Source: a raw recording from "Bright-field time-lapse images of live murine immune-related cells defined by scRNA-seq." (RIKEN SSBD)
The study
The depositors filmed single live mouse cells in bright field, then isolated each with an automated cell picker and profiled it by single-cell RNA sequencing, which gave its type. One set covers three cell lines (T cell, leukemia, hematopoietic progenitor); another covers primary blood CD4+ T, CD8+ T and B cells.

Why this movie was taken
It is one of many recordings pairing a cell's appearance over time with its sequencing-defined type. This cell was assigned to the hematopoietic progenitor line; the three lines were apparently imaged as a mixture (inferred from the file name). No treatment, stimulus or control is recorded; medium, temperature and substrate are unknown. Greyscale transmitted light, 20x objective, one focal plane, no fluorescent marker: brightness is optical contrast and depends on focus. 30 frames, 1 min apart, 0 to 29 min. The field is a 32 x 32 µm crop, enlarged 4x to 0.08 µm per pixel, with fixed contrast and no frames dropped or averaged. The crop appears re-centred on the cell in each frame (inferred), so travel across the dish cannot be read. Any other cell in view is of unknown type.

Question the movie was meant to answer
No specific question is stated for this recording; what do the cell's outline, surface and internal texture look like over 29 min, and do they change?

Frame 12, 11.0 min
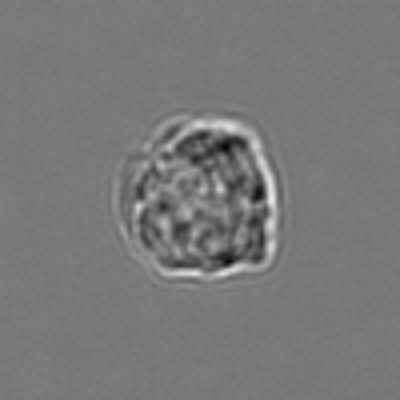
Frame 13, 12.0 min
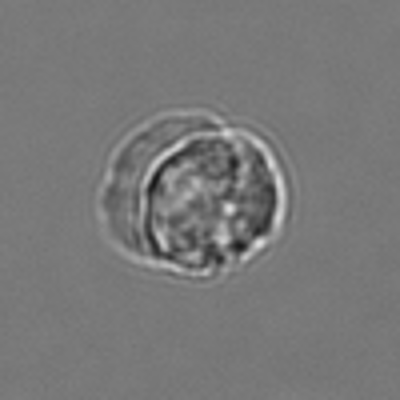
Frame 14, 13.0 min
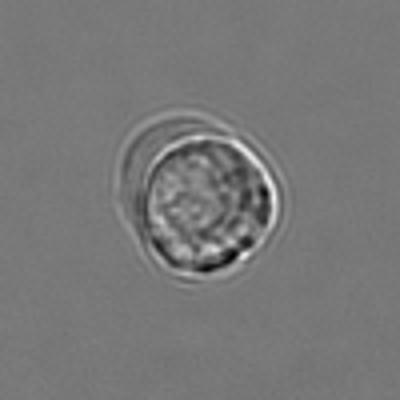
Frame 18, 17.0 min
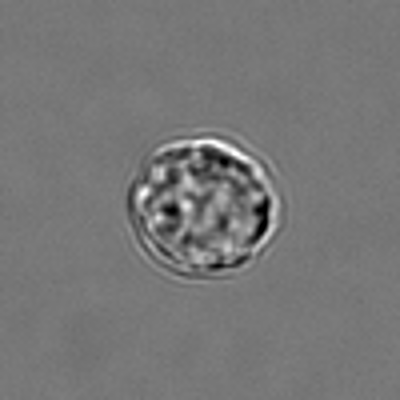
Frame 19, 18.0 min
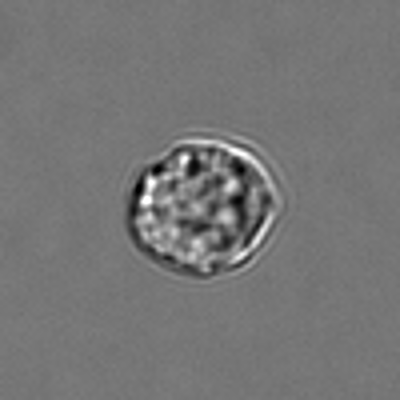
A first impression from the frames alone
Successive lobes on one flank become optically emptier, ending as a ghost-like blister that fades more than it shrinks. Seen: the 12 min lobe is pale but lined and faintly textured. The 13 min dome is smoother and nearly featureless. At 14 min the cell is almost a circle with only a faint second edge. At 15 min a dome nearly 4 µm deep has a hairline rim and contents almost as bright as the medium. At 16 min its outline is barely visible but still deep, and by 17 min it is gone. Known: an ordinary bleb fills with cytosol and gains contrast as cortex re-forms before it retracts. Inference: a dome that loses contrast while still large is odd for that cycle. It could hold increasingly dilute fluid, filtered through retained cortex or entering across a leaky membrane. It could also have burst or been shed, or be one long-lived bleb tilting out of focus, which would explain its apparent absence at 14 min. The one-focal-plane recording cannot separate these.

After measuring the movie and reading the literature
A faint, nearly clear bubble on a cell
In one movie of a blood-progenitor cell, a large rounded bubble looked almost as clear as the surrounding liquid for two frames and then vanished; it is probably an ordinary membrane bleb free of visible granules, but whether its faintness comes from focus or from thinner contents could not be tested.

What could not be tested comes first: one focal plane, one frame a minute and no dyes cannot separate a bleb with dilute contents from an ordinary bleb seen near focus. The cause is open. The claim rests on one dome, seen in two frames of one cell; none of five other movies shows an equivalent.

White blood cells push out blebs, blisters of membrane that fill with cytoplasm in seconds and are withdrawn over a minute or so. The first reader saw domes on one flank become emptier, ending as a ghost that faded more than it shrank.

The ghost is real. Its traced rim spans 18 grey levels at 15 min and 12 at 16 min, against at most 1.7 along the same arcs in dome-free frames 15 and 18-20. Its interior equals the medium within one grey level and is nearly smooth.

The sequence is not as described. Lobes at 12 and 13 min have equal rim contrast; none is visible at 14 min; the next is faint when first seen at full size. From 15 to 16 min contrast falls 33%, depth 28-39% and area about half.

Two causes fit. Bright field hides transparent objects at focus: in simulation, an unchanged bleb within half a micrometre of focus loses over half its rim contrast without broadening, as a dilute one would. At 15 min the adjacent body rim is weak too, and the dome/body ratio (0.41) matches earlier lobes (0.32, 0.46). A persistent bud in another cell lost 41, 64 and 54% of its rim contrast for single frames. Against this, at 16 min the ratio is 0.13 beside a strong body rim, a larger relative drop than the bud showed; at 13 min part of the body rim was weak while the dome rim stayed strong; and the faded bud kept texture (SD 12-27) where the ghost had 2.4-3.3. Focus alone is therefore insufficient: the dome must also lack visible granules.

I favour an ordinary granule-free bleb near focus at about one in two, dilute contents at about 30%, a leak or shed sac less.

Could processing have made it? Fourfold bicubic enlargement smooths edges, and fixed contrast and re-centring cannot create an arc present in two frames and absent from neighbours. No frames were averaged, by the record, so a double exposure is unlikely but was not checked in raw camera files. Minute sampling could make separate blebs look like one fading dome.

The nearest opened paper, PMC7028084, shows actin-free blebs in perturbed T cells. New here is only a single near-invisible example in an untreated progenitor. The record reports nothing on it. Phase imaging with z-stacks every few seconds would decide.

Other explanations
1. Bleb filled with lower-index, dilute fluid, about 30%. FOR: mean equal to medium, nearly smooth, ratio 0.11-0.13 at 16 min, points (b) and (c) against the focus reading; simulated rim contrast scales roughly with index difference (about 39-42% at 0.02, 9-11% at 0.005). AGAINST: at 15 min the ratio is unchanged; focus gives the same image; a smaller, thinner dome at 16 min would also lose contrast.

2. Burst, leaky or shed membrane sac, about 13%. FOR: gone within a minute, contents match medium. AGAINST: at 16 min a smaller dome is still joined to the cell; no debris seen; the cell continues. A brief leak that resealed, or bursting between frames, is not excluded.

3. Bleb far out of focus, under 5%. Simulated 8 um defocus widens the rim to about 2 um (narrow-illumination case); measured spacing is 0.56-0.72 um against 0.64-0.80 earlier.

4. One long-lived bleb hidden at 14 min, or the 16 min dome being a new bleb: undecidable at one frame a minute; overlaps the above.

5. Imaging or processing artefact, about 2%: see full report.

Unexplained: body texture SD rises from about 26 to 37-41 at 17-20 min and returns to 21.5 at 21 min; focus, height or transient condensation were not separated.

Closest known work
Nearest: PMC7028084 (opened, passages): blebs in Arp3-depleted T cells, actin-free on expansion, seen in bright field, 19 s expansion and 32 s retraction. Same: transient rounded immune-cell protrusions in bright field. Differs: perturbed cells; the passages read report no near-invisible contents. Left as new: only one example of an optically near-empty bleb in an untreated progenitor, cause unknown.
PMC4632591 (opened, passages): bleb cycle timing; modelling.
PMC7817837 (opened, passages): cytoplasm more fluid in expanding than retracting blebs; no refractive index in passages read.
PMC13083957 (opened, passages): liquid-phase cytoplasm driven into blebs, osmotic complex draws fluid in; nearest mechanism for a dilute bleb.
PMC5082891 (opened, passages): nystatin-treated cells with growing blebs; lipid vesicles lose contrast through transient pores; drug-made analogue of the leak reading.
PMC10778383, PMC5709380 (not opened): general blebbing.

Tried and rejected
Circle fitting locked onto the body in frames 16-17; discarded for arc tracing. Threshold body masks failed in several frames. Brightest-ring area suggested body shrinkage from about 97 to 70-80 um2 at 13-20 min, but total outline was not smaller than in other compact frames and ring choice depends on focus; not claimed. Automatic bud-interior segmentation landed on the halo; replaced by hand-placed discs, whose frame 24 and 30 discs sit partly near the bud edge. Far defocus rejected. An earlier wording that the bud lost 'half or more' of its contrast was too strong: 2 of 3 frames did; the third lost 41%.

